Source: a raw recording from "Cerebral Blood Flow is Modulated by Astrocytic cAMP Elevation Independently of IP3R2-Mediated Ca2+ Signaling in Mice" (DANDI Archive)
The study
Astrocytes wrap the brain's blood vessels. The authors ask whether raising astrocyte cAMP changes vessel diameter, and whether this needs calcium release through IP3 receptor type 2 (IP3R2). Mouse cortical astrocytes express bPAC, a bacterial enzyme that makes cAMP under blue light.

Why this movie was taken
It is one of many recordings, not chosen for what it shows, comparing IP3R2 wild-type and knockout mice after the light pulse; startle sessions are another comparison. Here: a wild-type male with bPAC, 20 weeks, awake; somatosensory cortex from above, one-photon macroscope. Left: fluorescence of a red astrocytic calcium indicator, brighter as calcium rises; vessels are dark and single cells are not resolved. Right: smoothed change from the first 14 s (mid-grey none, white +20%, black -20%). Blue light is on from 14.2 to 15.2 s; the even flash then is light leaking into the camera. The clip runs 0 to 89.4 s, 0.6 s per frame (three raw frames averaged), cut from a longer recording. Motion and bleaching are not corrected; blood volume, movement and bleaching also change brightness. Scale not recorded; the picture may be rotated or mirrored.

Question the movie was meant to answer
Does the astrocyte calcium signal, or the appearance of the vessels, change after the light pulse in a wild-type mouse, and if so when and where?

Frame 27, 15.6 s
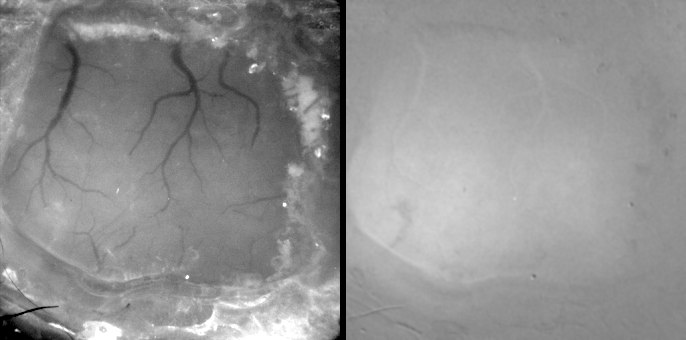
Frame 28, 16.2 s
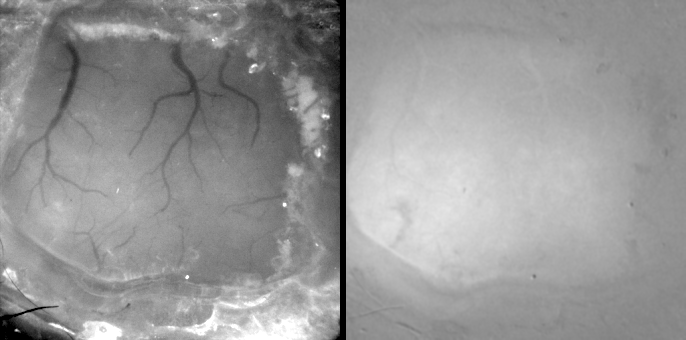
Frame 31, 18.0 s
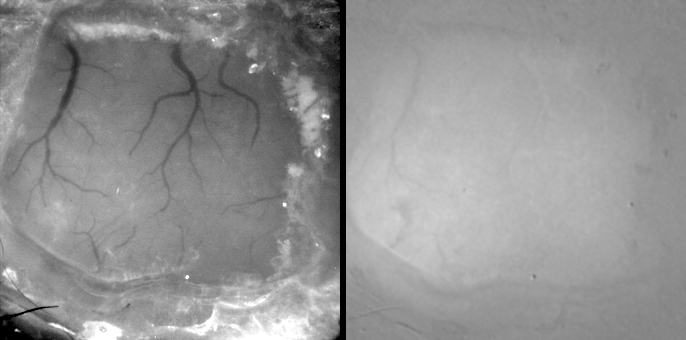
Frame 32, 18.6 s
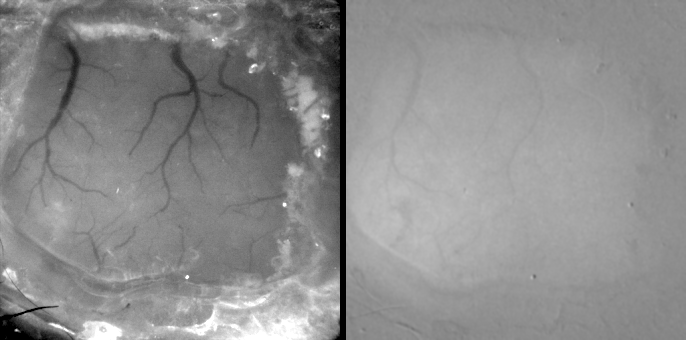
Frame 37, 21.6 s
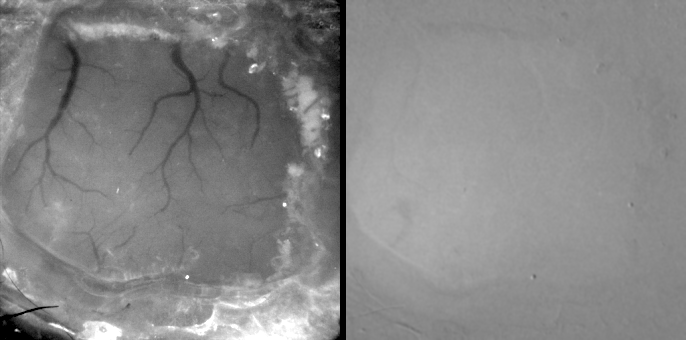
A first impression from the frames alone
The astrocyte signal keeps growing for over a second after the blue light ends, with no travelling front. Frames: the cortex is about 9% up at 15.6 s, when tissue outside is only 2 to 3% up. It crests near 12% at 16.8 s and is mostly gone by 24.0 s. Established knowledge: light leak ends with the lamp, and blue-light brightening of R-GECO1 decays with a sub-second half-life, so neither predicts growth in the dark. Inference: many astrocytes raise calcium together, driven by bPAC-made cAMP, by noradrenaline after the mouse notices the flash, or both. A knockout recording from the same dataset has a similar early rise, which makes a source other than IP3R2 worth considering. The signal is also brief compared with the expected lifetime of cAMP, so calcium may follow the rate of cAMP change or arousal more than the cAMP level.

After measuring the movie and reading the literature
Brain-window glow keeps rising after blue light
In three of five recordings, from one normal mouse and one mouse lacking a major astrocyte calcium-release channel, red light from an astrocyte calcium indicator kept brightening for about one to two seconds after a blue flash ended, but whether the growth is calcium or partly the indicator recovering from the flash, and what starts it, is untested.

Missing tests first: there are no bPAC-negative mice, no calcium-insensitive red protein and no adrenergic block, so neither calcium nor cAMP can be shown to cause what is seen.

What is seen is firm in this movie. When the lamp goes off, tissue outside the window falls to 2-3% above baseline, but the cortex stands near 9.6% and climbs to 12.2% at 16.8 s. The window mean gains 2.48 points in 1.2 s; the largest gain before the pulse is 1.29, and none of 108 later windows reaches it, although one comes to 2.24. The pattern keeps its shape, so no front is resolved at 0.6 s. The signal is mostly gone by 24 s. Frame averaging blurs the crest but cannot make the growth.

Three of five light recordings, from two mice, pass the same test: this one, a second trial of the same mouse, and one knockout. A moving mouse rises but not beyond its own unrest, and one trial that had started rising before the flash does not grow.

Calcium is the likely source of most of the raised signal (about 75%). Five to seven percent remains five seconds after lamp-off, longer than R-GECO1 photophysics would last, and photoactivation alone fits badly in all five movies. The growth itself is less secure (about 60%). Calcium-loaded R-GECO1 dims in blue light and recovers in about a second, and a decaying signal plus such recovery fits the main movie better than a simple calcium rise, with one more free term. Vessel contrast also shifts beyond noise, so blood is not fully excluded, though light-driven dilation should darken tissue.

For the trigger, sight of the flash or arousal now leads (about 45%). The nearest paper opened found that awake mice without an opsin responded to a blue LED with the same vessel dilation as opsin mice, and suggested they saw the light and were startled. Fast window-wide rises occur before the flash in one trial and with movement in another. Against it, the startle session of the same mouse never exceeds 0.73%, where an event like this one would remain at 9.6%; its stimuli and state are not stored. bPAC-made cAMP remains possible (about 30%).

The knockout rise hints that IP3R2 is not essential, but it is one recording from a mouse of other sex and age. That calcium follows the rate of cAMP change is untested. The source paper could not be read; its record shows the general measurement is its own.

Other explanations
Triggers of a calcium rise, with probabilities summing with the optical and other cases to about 100%.
1. Sight of the flash or arousal: about 45%. For: PMC10487464 saw the same transient vessel response to a blue LED in awake control mice without the opsin and suggested visual sensing of the light and startle-related activity; a 5% window-wide rise precedes the flash in rec_16130081 and rises accompany movement in rec_16130079; air puffs raise astrocyte calcium without measurable cAMP. Against: no movement burst in the main movie; the startle session of the same mouse shows at most 0.73%, while a main-like event injected into it would remain at 9.6% after detrending. Its stimulus times, strength and wakefulness are not stored, so it is a weak control.
2. cAMP from bPAC: about 30%. For: the enzyme is present; in neurons, bPAC-driven currents after a 50 ms pulse peak at 1.2 s and halve in 10 s. Against: no negative control; the signal halves in about 2.4 s; no cAMP was measured.
3. Mainly indicator optics: about 15%. Photoactivation alone is rejected if R-GECO-like (predicted F28/F27 0.34-0.65, observed 1.25). But calcium-loaded R-GECO1 dims about 40% and recovers with a time constant near 1 s, which gives growth in the dark. Alone it ends at baseline; with another raised signal it could explain the growth. The first reader missed this.
4. Blood volume: about 5%. Contrast does change beyond noise, but tissue brightening over diffuse vessels also changes it, and blue light dilates vessels in naive mice, which should darken tissue.
5. Lamp afterglow, motion or focus: about 5%.

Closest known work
Nearest: PMC10487464 (opened at passages): blue LED on thinned skull in awake mice gives a transient vessel dilation equally with and without the astrocyte opsin (14.5 and 17.9%), read as likely visual/startle. Same: blue light on an awake thinned-skull cortex. Differs: vessel diameter, not calcium; Gq opsin, 3 s. New here: only the calcium-indicator time course after a 1 s flash, in 3 of 5 recordings.
PMC3586699 (opened at passages): R-GECO1 brightening and dimming by blue light.
PMC6981284 (opened at passages): air puff raises astrocyte calcium without cAMP.
PMC5290324 (opened at passages): blue light dilates vessels in naive mice without astrocyte calcium rise; against a direct effect of light on astrocytes.
PMC12554215 (opened at passages): red-light cAMP enzyme in astrocytes; potentiation kept in IP3R2 knockouts, blood flow raised; no fast calcium trace in the passages read.
PMC8522238 (opened at passages): bPAC kinetics in neurons.
PMC13355343 (opened at passages): calcium drives cAMP in olfactory bulb astrocytes.
PMC4803174 (not open; abstract only): tDCS calcium surges across cortex, absent in IP3R2 knockouts; this speaks against an IP3R2-independent global rise.

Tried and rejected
Leak persisting into frame 27: outside tissue falls at once. Clipping: none in the main movie; two other movies re-measured on unclipped pixels. Motion: shift and difference energy do not follow the rise. Photoactivation only: worst fit in all five. Vessel width: not settled, contrast changes beyond noise. Apparent early/late spatial split in the knockout (r=0.75) was left-panel saturation; right panel r=0.986. My own earlier count of 3 of 4 repeats did not survive comparison with each movie's pre-pulse changes. My argument that varying crest times exclude optics is dropped: crest also depends on the mix of signals. A check failed on formatting and was rerun as a check.

